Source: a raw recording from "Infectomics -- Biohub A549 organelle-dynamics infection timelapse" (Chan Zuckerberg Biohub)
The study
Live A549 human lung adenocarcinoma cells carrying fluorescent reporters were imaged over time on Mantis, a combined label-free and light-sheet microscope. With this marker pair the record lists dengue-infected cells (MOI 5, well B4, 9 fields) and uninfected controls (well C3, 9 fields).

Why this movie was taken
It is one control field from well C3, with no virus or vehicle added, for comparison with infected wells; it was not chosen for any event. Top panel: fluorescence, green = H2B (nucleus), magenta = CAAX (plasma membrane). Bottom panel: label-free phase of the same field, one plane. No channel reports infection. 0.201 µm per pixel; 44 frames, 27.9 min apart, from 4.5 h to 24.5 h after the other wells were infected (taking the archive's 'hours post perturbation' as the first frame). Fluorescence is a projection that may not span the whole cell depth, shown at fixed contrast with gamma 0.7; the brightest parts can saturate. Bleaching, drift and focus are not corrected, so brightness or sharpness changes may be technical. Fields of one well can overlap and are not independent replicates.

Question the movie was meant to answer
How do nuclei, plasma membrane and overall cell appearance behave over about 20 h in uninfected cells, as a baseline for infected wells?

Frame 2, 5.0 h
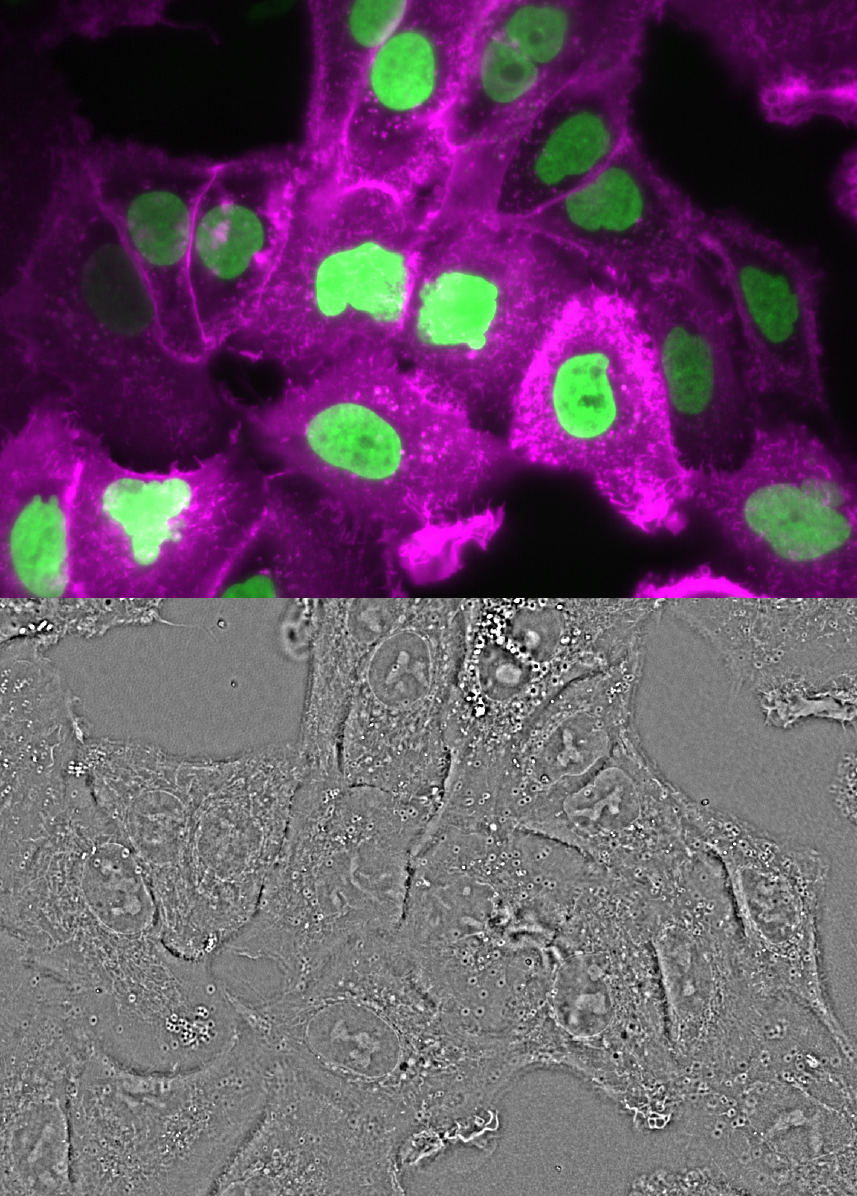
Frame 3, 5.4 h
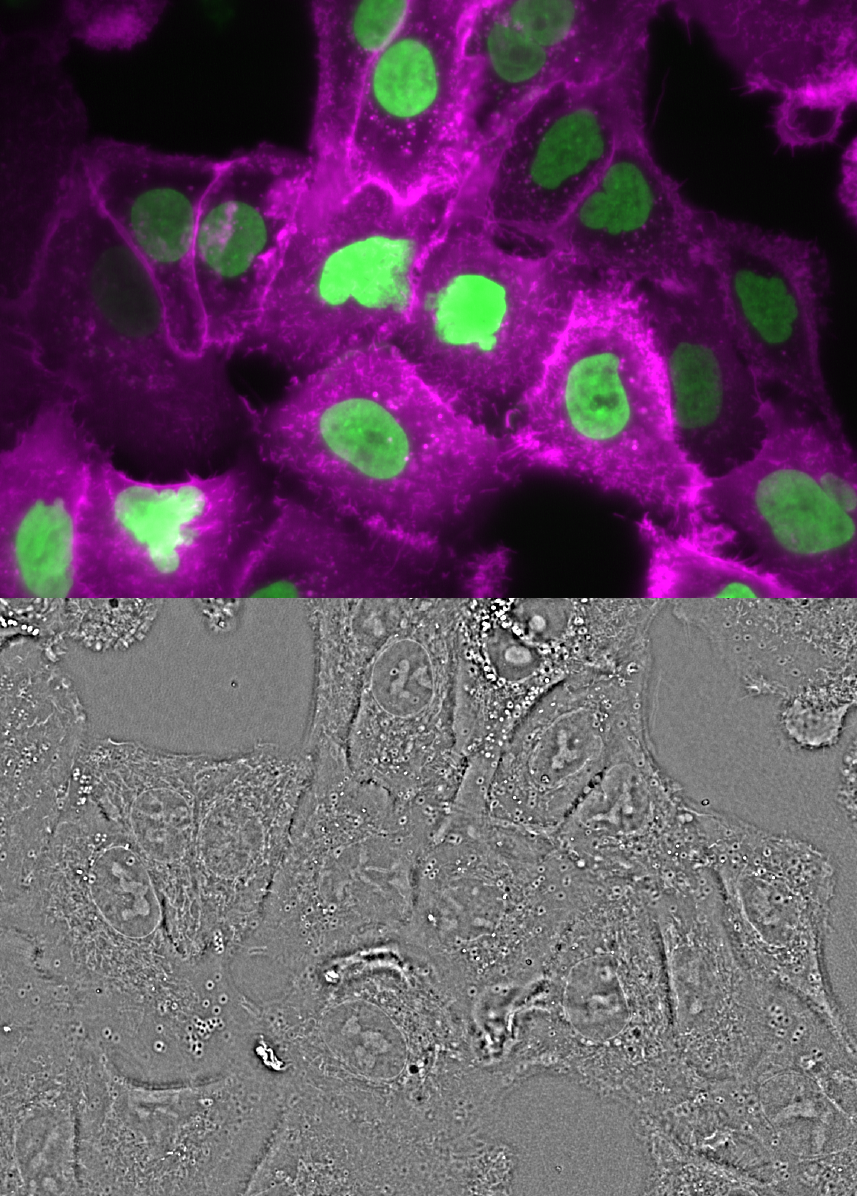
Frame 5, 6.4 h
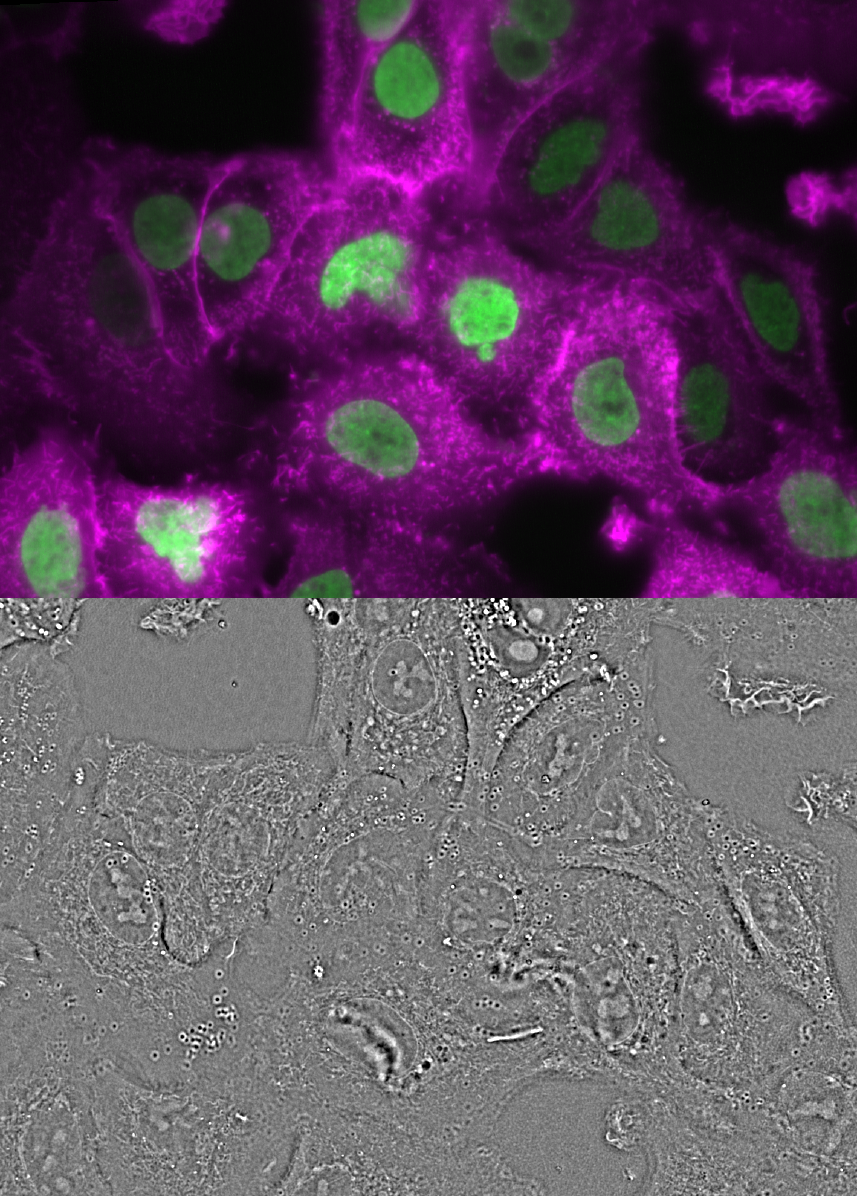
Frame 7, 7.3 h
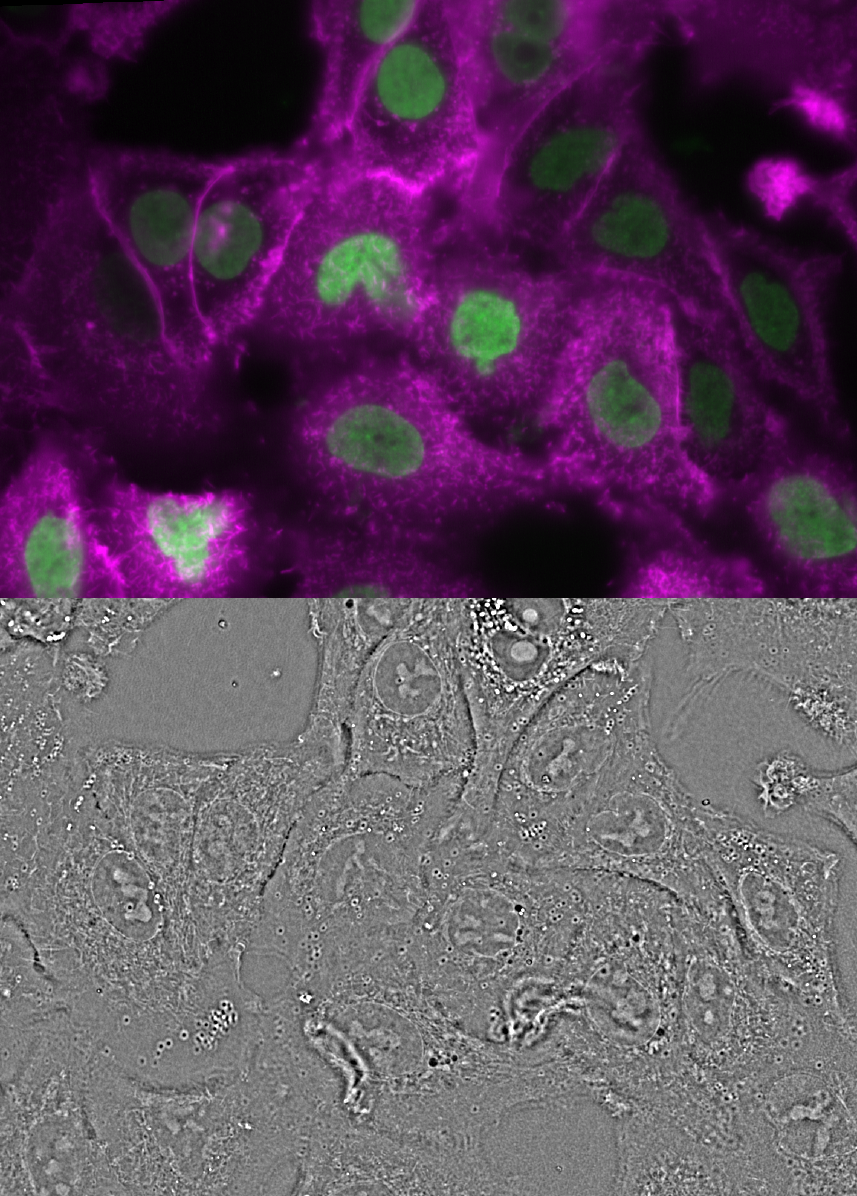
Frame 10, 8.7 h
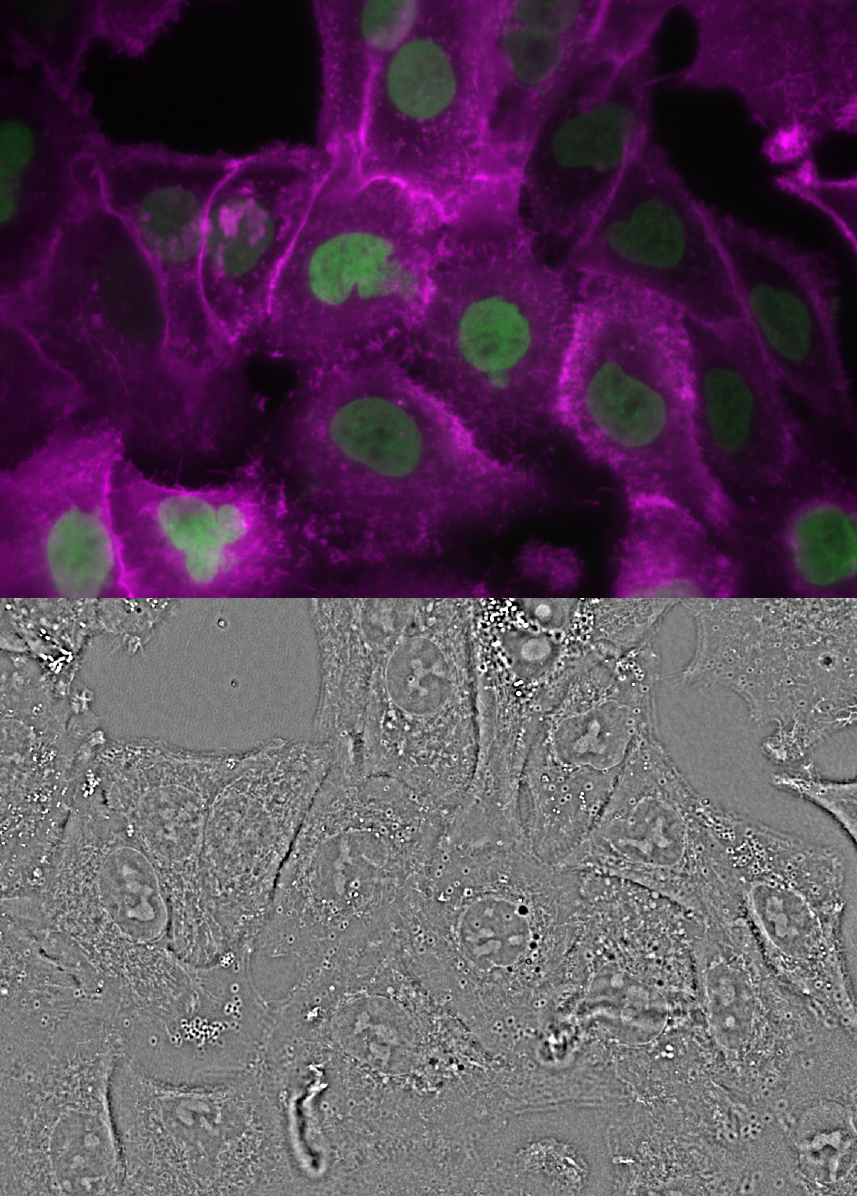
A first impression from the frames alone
The nuclear bud predates the large inclusion, which then enlarges beside the bud's neck. Seen: a small H2B bud hangs from this nucleus by 5.0-5.9 h, before any large inclusion. Dark inclusions at the nuclear edge enlarge from about 9 h, and the lower one becomes a round body next to the bud. The bud narrows to a strand by 24.5 h. The summary treats the inclusion as the deforming agent, but the order also allows the reverse: a pre-existing weak or lamina-poor envelope site could favour organelle accumulation or vacuole growth there. Known: nuclear buds and micronuclei often have weak lamina and can recruit ER and autophagic membrane. The causal direction is inference from one cell.

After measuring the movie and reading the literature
Growing droplet slides to an old nuclear bud
In one uninfected lung cancer cell, a small bud on the nucleus was there from the start, and a growing round droplet or vacuole that began on another side of the nucleus later came to lie against it, shortly before the bud thinned into a strand.

Cause cannot be tested here: there is one budded cell, no lamin, lipid or lysosome label, and no z-stack. What can be tested is order and place.

The order reported by the first reader is right. The bud is present from the first frames and hangs on a neck by 5.9 h. Until about 7.3 h no dark body wider than 1.4 µm lies at this nucleus. The lower inclusion then grows to 6.7 µm by 24 h.

The place is wrong. While 1.1 to 3 µm wide, this inclusion sat on the right flank, about 60-85° from the bud, with 6 to 8 µm between their edges. From 12.5 h it moved round the nucleus: gap 4.7 µm at 13.3 h, 1.4 µm at 17 h, contact at 18-20 h. The bud hardly moved, so drift and rotation do not explain this. The upper inclusion grew at least 105° from the bud, and the nucleus hollowed beneath it from 0.2 to about 1 µm. So 2 of 2 inclusions in this cell began away from the bud. That speaks against a bud site seeding them.

What happened after contact is less clear. The bud thinned to a strand at 21-24.5 h, after contact, which fits pushing by the inclusion. Against that, the bud had already lengthened at 12.4 h with the inclusion some 7 µm away, and early widths overlap late ones in a few frames. The perinuclear pocket that holds nucleus, bud and inclusions did not narrow, so squeezing is not supported either. I rate the inclusion as cause of the thinning only slightly better than even.

In five other movies no large inclusion lay at a stalked bud (0 of about 8 other cells with readable nuclei, one of them in this movie). Six had smooth or merely notched nuclei; two, in one control field, had inclusion clusters beside lobed nuclei. Those two keep open a loose link between irregular nuclei and inclusions, with no direction shown.

Projection could fake the late contact, but not the early 6-8 µm separation. The inclusion's nature is unknown.

The record has no paper and says nothing of this. Droplets denting nuclei is known in fat-loaded hepatocytes (PMC10120019); buds from bridges or early interphase that last for hours are known (PMC2851613; PMC13761373), as are stalked buds (PMC3206950). What remains is a single-cell anecdote of an inclusion reaching an older bud, useful mainly as a caution that late adjacency is not shared origin.

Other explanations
(a) First reader's reversal, the bud site favours inclusion growth. Against: 2 of 2 inclusions began elsewhere; 6 of about 8 readable other cells have inclusions by unlobed or merely notched nuclei. For: 2 of 8 have clusters beside lobed nuclei, and the last 1.7-2 µm of growth was beside the bud. As an origin effect about 5%; as late capture of a passing inclusion about 10-15%. 
(b) The inclusion made the bud: excluded by order. 
(c) Bud thinned independently: about 45%. Lengthening began before contact. Squeezing by a narrowing cell was tested: the CAAX-poor pocket was 13.5-15.9 µm wide at the nucleus and 10.5-12.5 µm near the bud from f30 to f44 with no narrowing trend, so simple narrowing is not supported; the pocket does become more pointed by eye. 
(d) Nuclear rotation: the bud stayed in place while the inclusion moved, so not the explanation. 
(e) Shared confinement in the pocket brought them together: compatible, and part of the best explanation. 
Inclusion identity (lipid droplet or fluid vacuole): cannot tell; dark with bright rim in one phase plane, excludes both reporters, no CAAX rim.

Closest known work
Nearest: PMC10120019 (opened, passages): lipid droplets indent nuclei of oleate-treated primary human hepatocytes. Same: round cytoplasmic bodies dent nuclei. Differs: fat-loaded hepatocytes; no pre-existing bud in the passages read. 
PMC13761373 (opened, passages): nuclear blebs typically form within 12 h after mitosis and are often long-lived. Same: persistent bud. Differs: NLS-GFP; searching it for 'vacuole' and 'lipid droplet' returned no passage. 
PMC2851613 (opened, passages): H2B-GFP HeLa, buds from chromatin bridges or in interphase. Same marker and structure; no inclusion in passages read. 
PMC3206950 (opened, passages): buds on thin chromatin stalks, lamin B1-negative, coupled to membrane blebbing. 
PMC9971051 (abstract only): nuclear budding vesicles carry OTX2 to lysosomes; a lead only. 
Left as new: only the single-cell sequence of an inclusion moving to an older bud, which I did not find in print; it is an anecdote.

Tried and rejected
A check tracking held a small neighbour (about 1.1 µm) in f8-16 and gave gaps up to 11 µm; a check positions are used instead in a check. Its neck width mixed bud and neck, and a check's mean width depended on the segmented core; both replaced by the FWHM profile of a check. My earlier idea that the cell narrows around the nucleus as the bud thins was measured and not supported. The concavity test did not show steady indentation by the lower inclusion before contact, so none is claimed; its f34 value (2.5 µm) is inflated by the bud cleft. 
Could processing cause it? The fluorescence is a projection and phase one plane, so apparent contact could be overlap at different depths; H2B and CAAX voids inside the inclusion and abutting outlines argue against, not finally. A projected gap of 6-8 µm cannot come from overlap, so early separation is safe. Saturation (f1-3) and bleaching affect bud brightness, hence relative thresholds; thinning by bleaching alone is unlikely since FWHM is self-normalised, but faint tails may be lost. Frames 27.9 min apart leave the inclusion's identity across f15-17 to be judged by continuity of size and place.

